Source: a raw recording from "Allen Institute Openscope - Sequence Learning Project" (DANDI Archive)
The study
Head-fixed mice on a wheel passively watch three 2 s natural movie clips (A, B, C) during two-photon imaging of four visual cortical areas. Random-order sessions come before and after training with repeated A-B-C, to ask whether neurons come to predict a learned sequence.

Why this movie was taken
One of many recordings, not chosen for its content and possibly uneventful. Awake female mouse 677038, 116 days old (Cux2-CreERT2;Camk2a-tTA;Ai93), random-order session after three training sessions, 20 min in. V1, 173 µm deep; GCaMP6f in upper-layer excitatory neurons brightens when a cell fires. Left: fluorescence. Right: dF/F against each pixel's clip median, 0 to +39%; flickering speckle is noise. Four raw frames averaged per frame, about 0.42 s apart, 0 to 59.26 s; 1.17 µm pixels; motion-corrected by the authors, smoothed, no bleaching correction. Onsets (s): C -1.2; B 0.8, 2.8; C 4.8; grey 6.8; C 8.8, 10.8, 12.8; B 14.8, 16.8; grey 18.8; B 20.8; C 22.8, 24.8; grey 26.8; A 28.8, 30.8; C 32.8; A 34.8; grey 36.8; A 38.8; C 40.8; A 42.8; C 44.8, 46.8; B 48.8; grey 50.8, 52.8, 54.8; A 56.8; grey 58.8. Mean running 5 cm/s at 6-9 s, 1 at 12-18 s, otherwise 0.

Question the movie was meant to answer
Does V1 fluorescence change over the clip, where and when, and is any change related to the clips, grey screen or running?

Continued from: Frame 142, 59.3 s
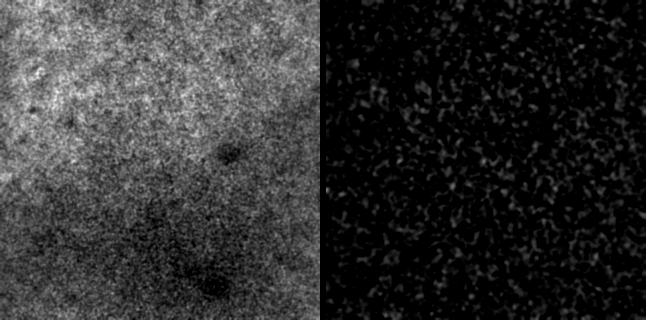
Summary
In V1, thalamic and cortical inputs drive layer 2/3 pyramidal neurons to spike; calcium enters and GCaMP6f brightens until it is cleared. Over this minute a few neurons at a time fire briefly against a mostly quiet population, and many return at fixed places and fixed moments of a clip. One neuron fires late in B in all six presentations, rising 1.2 to 1.5 s after onset (2.1, 4.2, 16.0, 18.1, 22.3, 50.0 s). Another fires early in A in five of six (29.0, 34.9, 39.1, 43.3, 57.2 s), and also in one C (5.5 s). Other cells recur about 1.2 s into A (31.9, 36.1, 39.9, 44.1, 58.0 s), in mid-C (10.1, 24.0, 26.1, 46.2, 47.9 s) and late in C (24.4, 26.5, 34.5, 46.7, 48.8 s). Some fire in grey: one edge cell in three grey screens (8.4, 28.2, 55.5 s), although grey from 50.9 to 55.1 s is nearly silent. Activity is busiest from about 3 to 12 s. The field-wide level mostly rises early in clips and falls late.

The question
Yes for the clips, less clearly for grey and running. Fluorescence changes in scattered somata and across the whole field. The late-B cell responds in six of six Bs and shows only decaying glow elsewhere; the early-A cell fires in five of six As, whatever came before. Across all active cells, clip identity and phase explained more of the activity than in any of 1000 shuffles of the clip labels, though sparse sampling and few repeats limit weaker cells. Grey does not abolish firing, and an edge cell active in three of seven full grey screens may prefer it. Strong transients numbered about two to three per frame between 3 and 12 s but about 0.6 after 18 s. That busy spell includes the run at 6-9 s but begins before it, so one run cannot show that running caused it; a cell active only from 6.3 to 13.4 s could reflect the run, arousal or clip C. The field-wide level follows clip phase but is probably mostly screen light.

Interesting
First, different cells favour different moments: mid-C then late C, early A then mid-A, late B. Each probably responds to a particular scene. Other work in mouse V1 found sparse responses at precise times in a natural movie, with variable gain (PMC8397750). I am confident for the late-B and early-A cells, moderately so for the others. Trial averages across the full session, compared with shuffled onsets, would test it.

Second, the early field-wide rise is about as large in dim tissue as in bright, although resting fluorescence differs about 1.5-fold, and a similar clip-locked time course appears in other sessions of this mouse and in area AM of another. That favours screen light reaching the detector over pooled neuropil calcium. Late in B and C bright tissue stays relatively higher, so neuropil probably adds a smaller part. Recording with the laser off while clips play would settle it.

Third, the same clip C recruits far fewer strong transients later in the minute than between 4.8 and 12.8 s. Falling arousal after the run or adaptation to repeats could cause this; I cannot choose, because the stimulus mix also changes and this is a single minute. Pupil size and more running bouts would separate them. The abrupt loss of some bright somata needs no movement in depth: the surrounding texture stays stable and GCaMP6f can fade that fast.

